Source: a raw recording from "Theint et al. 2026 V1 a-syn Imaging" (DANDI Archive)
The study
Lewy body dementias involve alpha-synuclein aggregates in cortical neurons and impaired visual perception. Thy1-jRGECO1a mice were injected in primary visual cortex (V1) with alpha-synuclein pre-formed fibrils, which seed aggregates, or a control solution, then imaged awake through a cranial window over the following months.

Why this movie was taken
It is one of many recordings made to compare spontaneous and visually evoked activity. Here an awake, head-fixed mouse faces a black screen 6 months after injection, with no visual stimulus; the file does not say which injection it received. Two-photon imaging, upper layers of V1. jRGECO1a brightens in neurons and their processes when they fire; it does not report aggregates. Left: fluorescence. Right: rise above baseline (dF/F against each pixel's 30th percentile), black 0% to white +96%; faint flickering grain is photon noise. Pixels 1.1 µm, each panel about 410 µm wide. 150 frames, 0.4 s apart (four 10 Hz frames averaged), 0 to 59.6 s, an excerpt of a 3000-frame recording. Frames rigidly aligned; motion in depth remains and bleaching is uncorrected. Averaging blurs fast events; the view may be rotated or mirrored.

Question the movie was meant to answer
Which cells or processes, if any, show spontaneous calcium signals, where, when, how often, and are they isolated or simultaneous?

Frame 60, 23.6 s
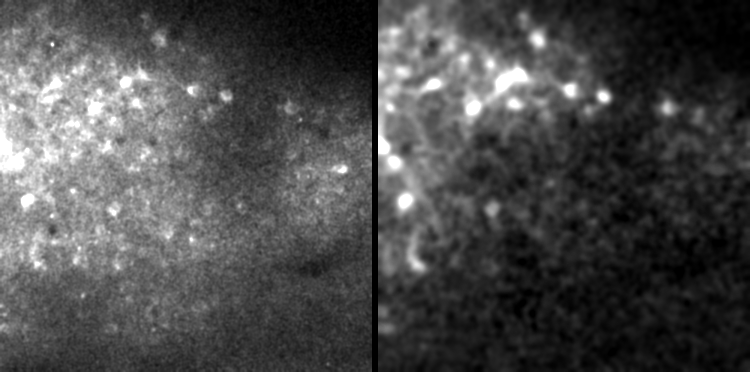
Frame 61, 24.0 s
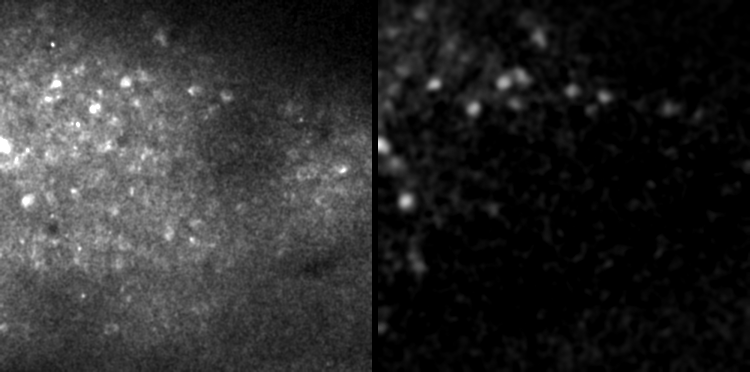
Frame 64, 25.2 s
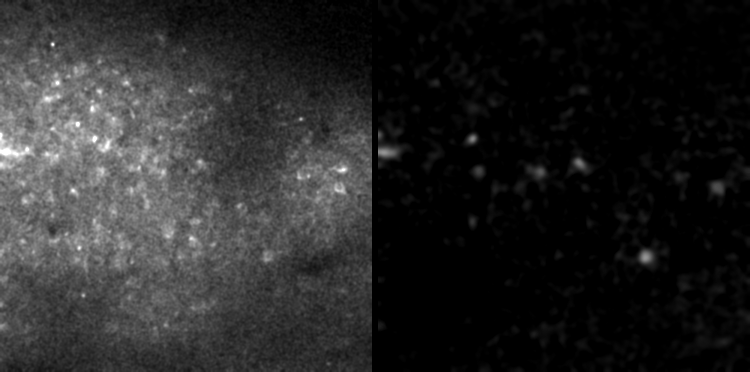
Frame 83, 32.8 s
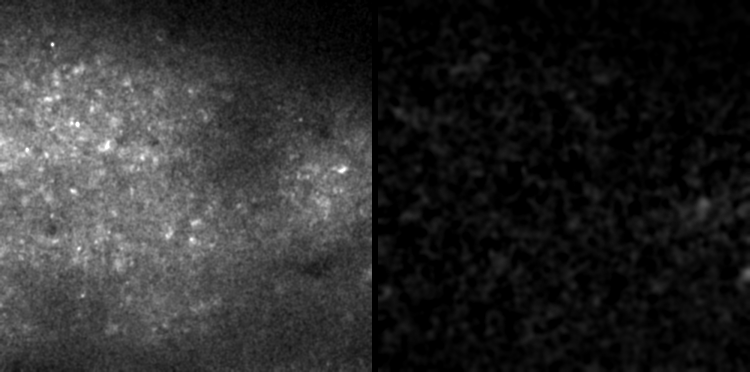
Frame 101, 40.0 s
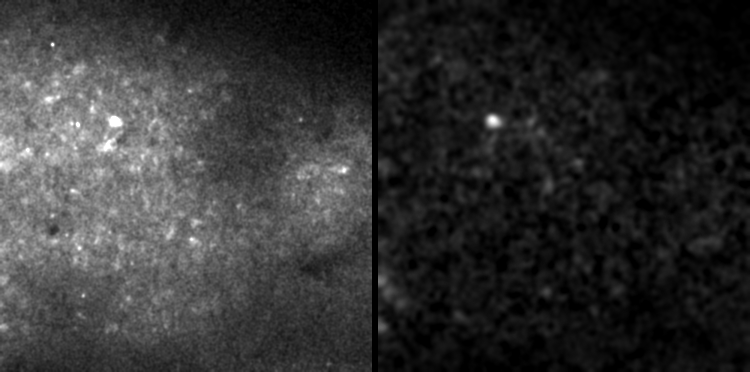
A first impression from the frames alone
The repeated group event fills the same bounded territory, with an oblique edge inside well-labelled cortex. At 23.6 and 53.2 s the same somata, processes and neuropil rise together. In both events the neuropil rise stops along an oblique boundary, although labelled tissue continues past it and contains cells that fire at other times. The notes establish that the cells repeat but do not explain the edge. It could mark a local input domain, such as a patch of axonal projection, a retinotopic or areal border, or a local recurrent ensemble. The edge does not follow one image row, so it does not look like a movement affecting only part of a raster scan. A tilted depth shift could still give an oblique edge.

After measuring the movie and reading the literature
Brief cortical bursts keep one fixed border
In one patch of one mouse's visual cortex, three brief bursts seen in two one-minute excerpts all lit the same tissue and stopped at the same line to within about 4 µm, although equally bright tissue with active cells continued beyond it; what draws the line is untested.

What cannot be said comes first: no test here identifies the cause. There is no LFP, behaviour, z-stack, retinotopy or injection identity, and the source paper could not be opened.

What is seen is solid but small: three events, one field, one mouse. At 23.6 and 53.2 s a patch of at least 0.026 mm2 brightens as a whole, neuropil by 43-57%, and is nearly back to baseline 0.4 s later. The two maps overlap 92% at half maximum; their borders differ by a median 3 µm. Labelling does not make the edge: baseline fluorescence is highest there, and sites active at other times are as dense beyond it as inside. The edge is tens of µm wide rather than a step, and only one side of the patch is in view.

The gratings recording of the same field, displaced about 38 µm, contains the same event at frame 140. The patch moved with the tissue (neuropil match 0.958 against 0.763 unshifted) and its border lies within 3-4 µm of both earlier ones. This excludes a scan or averaging origin. A small image shift accompanies event 1 but hardly the gratings event, and no inside pixel dims. Four other fields show no such event in one minute each.

Two conclusions I first drew did not survive checking. The border is not wholly absent from ordinary activity: it cannot be told from arbitrary lines in black-screen quiet frames, but in gratings quiet frames it slightly exceeds all 60 (0.049 against 0.048 at most). That margin is thin, each half of the clip falls within the nulls, and the best arbitrary lines mostly overlap the patch, so a broad gradient would do. Nor are the event cells reserved for the event: chosen fairly, they are active otherwise about as often as neighbours (2/9 against 15/42; 4/8 against 13/39). The same cells do recur (26 sites in both events, amplitudes r = 0.93; 13 of 22 at gratings frame 140 against 1 of 93 others).

These corrections favour a local ensemble or shared-input patch (45%) over a focal interictal-like discharge (38%), without deciding. Interictal events in V1 are brief, confined and fixed in map, and indicator mice can have spontaneous ones, but here few cells join. A laminar edge (12%) needs a z-stack. The kind of event is known; a drug-free border repeating within a few µm was not found in the literature searched. No alpha-synuclein link is shown.

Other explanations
(1) Focal interictal-like (epileptiform) discharge, about 38%. For: all-or-none, stereotyped, under 0.8 s, fixed map, 3 of 3 identical borders, little trace of the border in black-screen quiet frames. Against: a drug-induced V1 focus recruits most neurons (PMC5223162), here about a fifth of structural inside sites; 3 events in 2 min (0.025 Hz) against >0.1 Hz in GCaMP6 lines (PMC5604087). Untested: LFP. (2) Retinotopic or areal border: a version of the shared-input reading, not testable; no 4-s grating response was detected inside or outside, so the gratings clip is no control. (3) Laminar edge or tilted plane, about 12%. For: uneven field; only a broad, one-sided edge in many strips. Against: equal density of quiet-active sites and baseline peaking at the edge. Untested: z-stack. (4) Tilted depth shift or motion, about 3%. In event 1 there is a 0.2-0.6 px shift in every block and local image correlation inside drops to 0.66-0.75 (typical 0.80-0.89), which goes against a purely still frame; but event 2 shifts 0.4 px or less, the gratings event 0.2 or less, both sides alike, no inside pixel dims, and somata stay lit a frame longer. (5) Raster, averaging or display artefact, about 1%: the patch follows the tissue when the field is displaced 34-36 px. (6) Astrocytic or vascular wave, about 1%: too fast.

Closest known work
Nearest: PMC5223162 (opened, passages): two-photon of bicuculline-induced interictal spikes in mouse V1; brief, simultaneous, localized to the treated area. Differs: drug-induced, anaesthetised, all neurons in the field recruited, border not mapped in passages read. PMC5550430 (opened, passages): awake V1, picrotoxin; interictal events are standing waves with a fixed map. Differs: drug, widefield, mm scale. LEFT AS NEW: a drug-free case whose border was measured inside a two-photon field and repeats within about 4 µm in 3 events. Others: PMC5604087 (opened, passages): spontaneous epileptiform events in GCaMP6 mice, also seen with two-photon; nearly always bilateral, usually absent from visual cortex. PMC8643497 (opened, passages): striatal alpha-synuclein fibrils raise S1 L2/3 activity and whisking-related synchrony; no pair-correlation difference when stationary. PMC5519560 (opened, passages): V1 neuropil coherent over 200 µm with gentle fall-off, no border in passages read. PMC6181368 (opened, passages): Thy1-jRGECO1a half-decay 110-180 ms, fits the recovery; no hit for epileptiform activity. PMC5879108 (review, opened, passages). PMC7859835 (search abstract only): interictal discharges in hippocampus of alpha-synuclein transgenics.

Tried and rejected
WITHDRAWN on recheck: (a) 'ordinary activity shows no such line'. A check suggested it (-0.004/0.019 in black screen, positive control 0.086/0.113), but a check gave 0.049 in gratings quiet frames, above all 60 null lines; a check shows this is marginal and overlaps a broad gradient. (b) 'event cells are largely silent otherwise' (3/26 vs 87/96): the comparison was circular, and fair picks show no clear difference (2/9 vs 15/42; gratings 4/8 vs 13/39; event-picked 7/22 vs 34/93). Event cells at gratings frame 140: 13/22 vs 1/93 at the exact pixel, 17/22 vs 4/93 with 5-px slack, random pixels 1% and 4%, kept. Raster or stripe artefact: rejected. Depth motion: disfavoured. Edge from labelling: rejected. Smaller partial events: none convincing; best template projections 0.13 (main) and 0.20 (gratings frames 78, 81; correlation 0.6, 3.3 SD), so weak partial events in gratings are not excluded. Visual drive at 4 s: no signal anywhere, uninformative. PROCESSING: the contrast, dF/F panel and rigid alignment cannot draw it, since I used the fluorescence panel and a tissue-locked repeat; averaging four frames hides onset order and any sweep across the patch; the 60-s excerpts may have been picked for activity, so rates are not representative. Scripts in checks stopped midway and were rerun.

